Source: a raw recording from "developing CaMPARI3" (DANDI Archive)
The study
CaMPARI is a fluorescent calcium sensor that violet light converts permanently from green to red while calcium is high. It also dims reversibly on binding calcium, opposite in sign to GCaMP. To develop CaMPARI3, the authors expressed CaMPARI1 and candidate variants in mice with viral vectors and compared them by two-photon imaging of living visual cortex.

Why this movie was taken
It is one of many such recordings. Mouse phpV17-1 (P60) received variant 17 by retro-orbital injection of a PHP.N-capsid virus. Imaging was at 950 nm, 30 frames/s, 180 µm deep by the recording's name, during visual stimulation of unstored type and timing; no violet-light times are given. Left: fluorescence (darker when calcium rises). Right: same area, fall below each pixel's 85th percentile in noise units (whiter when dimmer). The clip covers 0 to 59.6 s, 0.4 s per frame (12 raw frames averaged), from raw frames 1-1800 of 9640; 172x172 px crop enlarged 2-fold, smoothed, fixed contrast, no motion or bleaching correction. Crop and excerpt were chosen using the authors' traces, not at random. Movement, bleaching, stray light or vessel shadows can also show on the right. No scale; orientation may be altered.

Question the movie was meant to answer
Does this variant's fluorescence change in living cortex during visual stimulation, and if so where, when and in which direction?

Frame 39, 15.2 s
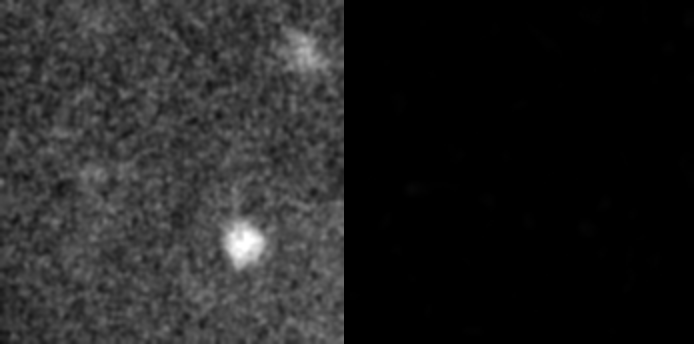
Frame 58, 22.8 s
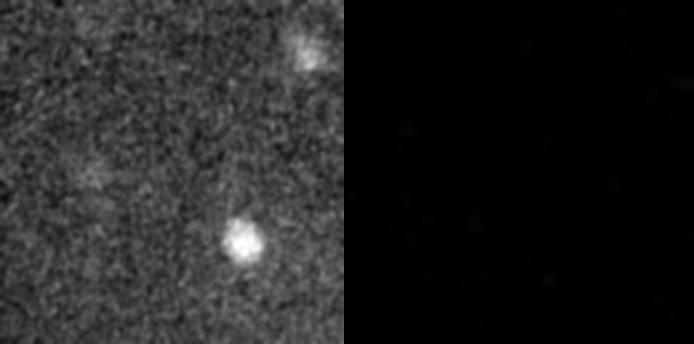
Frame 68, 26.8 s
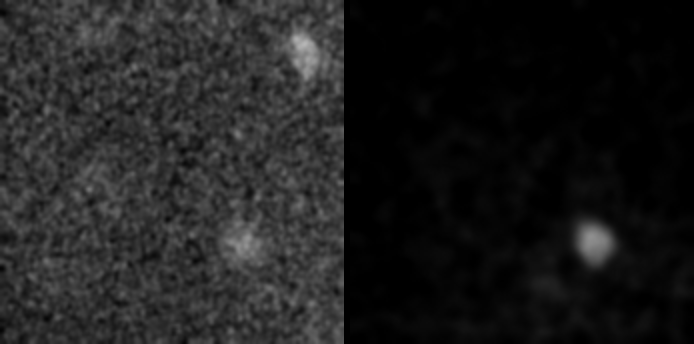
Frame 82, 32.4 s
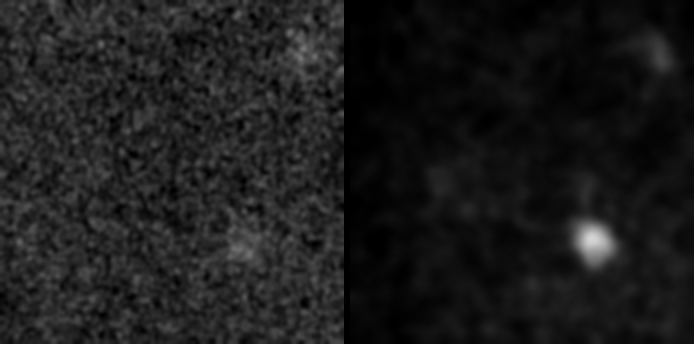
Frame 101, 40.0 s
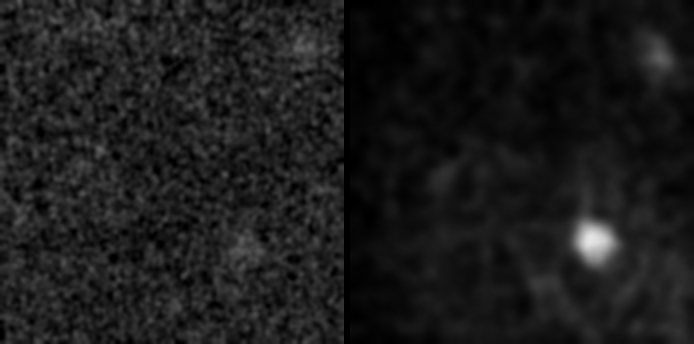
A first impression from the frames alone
Dimming crosses the tissue as a slow front, like spreading depolarization. Frames: after about 24 s of steady signal, the bright soma and nearby neuropil dim from about 24.6 s. The far neuropil follows about 1.5 s later, and the second soma starts at about 27.1 s. Known: a calcium-bound CaMPARI-type sensor dims, and spreading depolarization moves at millimetres per minute while loading cells and neuropil with calcium. Inference: the pace of a few soma diameters per second fits if somata are 10 to 12 µm wide. The background mentions no such event, which would make this an accidental recording of a pathological wave with an inverse sensor. Tilting tissue or progressive loss of light are the main rivals.

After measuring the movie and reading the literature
A slow darkening wave crosses living visual cortex
In one of six brain recordings, all three visible cells and the tissue between them darkened one after another across the picture and stayed dark for about 30 seconds, as would be expected if a slow wave of massive calcium entry, possibly a spreading depolarization, crossed the cortex.

What could not be tested comes first: tissue voltage, a calcium-insensitive colour, the field outside the crop, and the 260 s of recording after this clip. The cause is inferred; the ordered dimming is measured, in one event, in one movie of six.

All three visible cells and all four neuropil bands fall after 24 s and stay low for about 30 s. The fall starts at the bottom of the crop and reaches the top 2.2 s later. That order appears in 4 of 4 column strips and survives wider cell masks. None of 12 simulated simultaneous falls, and none of 58 overlapping shifts of the movie's own fluctuations, gave such a slope, and a planted front was recovered. Against a pure wave, all bands reach three-quarter fall together at about 32 s, so a slower shared fall is also present.

Averaging 12 frames and smoothing by 0.4 s blur timing alike everywhere and cannot make a 2 s ordered delay. Clipping affects soma 1's starting brightness, not neuropil. The excerpt was chosen for a strong dip, so its frequency cannot be estimated, and no motion correction was applied.

One global loss of light is excluded: at about 26 s one cell has 0.66 of its light and another 0.99. A large focus shift is unlikely, because late neuropil texture still matches the earlier texture (0.47; at most 0.19 for 500 random shifts), and the main cell keeps its profile. A small shift, swelling or blood absorption may contribute.

Calcium can account for the size. CaMPARI1's published response implies about 14% of its brightness at saturation, and CaMPARI2's about 11%. One of three cells ends near that, at 11%; the other two keep about a quarter. Visual responses are about 10%. The nearest paper opened, PMC11782206, shows an injury-evoked spreading depolarization with a continuous front, somatic recruitment and elevation outlasting the wave in some cells. With a field size borrowed from similar studies, the front here moves at roughly 1.3-2 mm/min, on the slow side, and is an upper bound if oblique.

I hold a spreading-depolarization-type event, reversible or terminal, at about 60%. Seizure is the main rival. I withdraw an earlier reading that neuropil darkens before its soma: it holds clearly in 1 of 3 cells.

None of five other clips shows it, including one from the same mouse. The record does not mention it, and ten searches found no CaMPARI recording of this kind. What would be new is the inverse sensor and the lack of a stated trigger. The uncropped field, the later frames and the animal's log would decide.

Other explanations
1. Seizure or other sustained hyperactivity, about 17%. FOR: also propagates and loads cells. AGAINST: smooth plateau without visible oscillation, though slow unbinding (0.29/s for CaMPARI1) and the 0.4 s averaging would smooth it.
2. Axial shift, swelling or tilt, about 8%. Tested: late neuropil texture, high-passed with cells masked, correlates with the pre-event texture at 0.47 (500 random shifts: maximum 0.19); corrected for noise about 0.72; best alignment about 4 by 2 enlarged px. The main cell keeps its profile. So mostly the same plane. Not perfect identity: a small axial shift can contribute. Neuropil brightness in the same mouse 20 µm shallower is similar (175.5; field and power may differ).
3. Loss of laser light, immersion water or gain, about 6%. A single global factor is excluded: at 26.0-26.4 s soma 1 is at 0.66 and soma 2 at 0.99 (offset 90 assumed). Noise against mean keeps its slope (0.56 and 0.57), against a gain drop. An edge at or above the brain surface would be blurred over about 270 µm at 180 µm depth for 0.8 NA (inference; objective from a similar study). The late, simultaneous part of the fall could include some light loss.
4. Bleeding or vascular absorption, about 6%. Not excluded, especially for the shared slow part; no vessel resolved.
5. Acidification dimming the protein, about 3% alone; could accompany the favoured event.
6. Bleaching: excluded by the abrupt, ordered onset.

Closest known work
NEAREST, PMC11782206 (opened, passages): two-photon GCaMP imaging of injury-evoked spreading depolarization in mouse cortex. Same: slow continuous front through neuropil and somata, very large signal, some cells elevated tens of seconds longer. Differs: positive sensor whose wave saturated the detector, deliberate injury, somatosensory cortex, awake mice. Left as new here: an inverse CaMPARI-type sensor and no stated provocation, if the event is of that kind.
PMC9871923 (opened, passages): CaMPARI1 and 2 in mouse V1 at 950 nm, visual dimming of about 7-10%; no wave in passages read.
PMC6202339 (opened, passages): CaMPARI1/2 calcium response and kinetics; supports the saturation argument only.
PMC10445687 (not opened, abstract): spontaneous spreading depolarizations in Scn1a-deficient mice by DC-band EEG.
Enger et al. 2015, cited in PMC11782206 for KCl-evoked waves, was not found or opened.
Ten searches found no CaMPARI recording of spreading depolarization.

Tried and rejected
Neuropil darkening before its soma: fitted onsets lead in 3 of 3 cells (0.2-1.0 s), but at quarter fall it holds clearly in only 1 of 3 (soma 2; soma 1 is 0.1 s the other way, soma 3 tied). Withdrawn. 
Per-block half-fall map: too noisy alone (plane-fit R2 0.11-0.20). 
Radial spread from soma 1: r 0.12 at quarter fall, 0.44 at half fall; not claimed. 
Dark offset from photon noise: about 90 here, 113-259 in the other movies because real fluctuations enter; ring-subtracted contrasts are used instead, and percentage falls between movies are nominal. 
Soma centre lagging rim: clipping before the fall could cause it; dropped. 
Late rise as recovery: a few units; not claimed.
Raw (not high-passed) base/late neuropil correlation is -0.001, because the broad brightness gradient reverses: neuropil falls more at lower right.

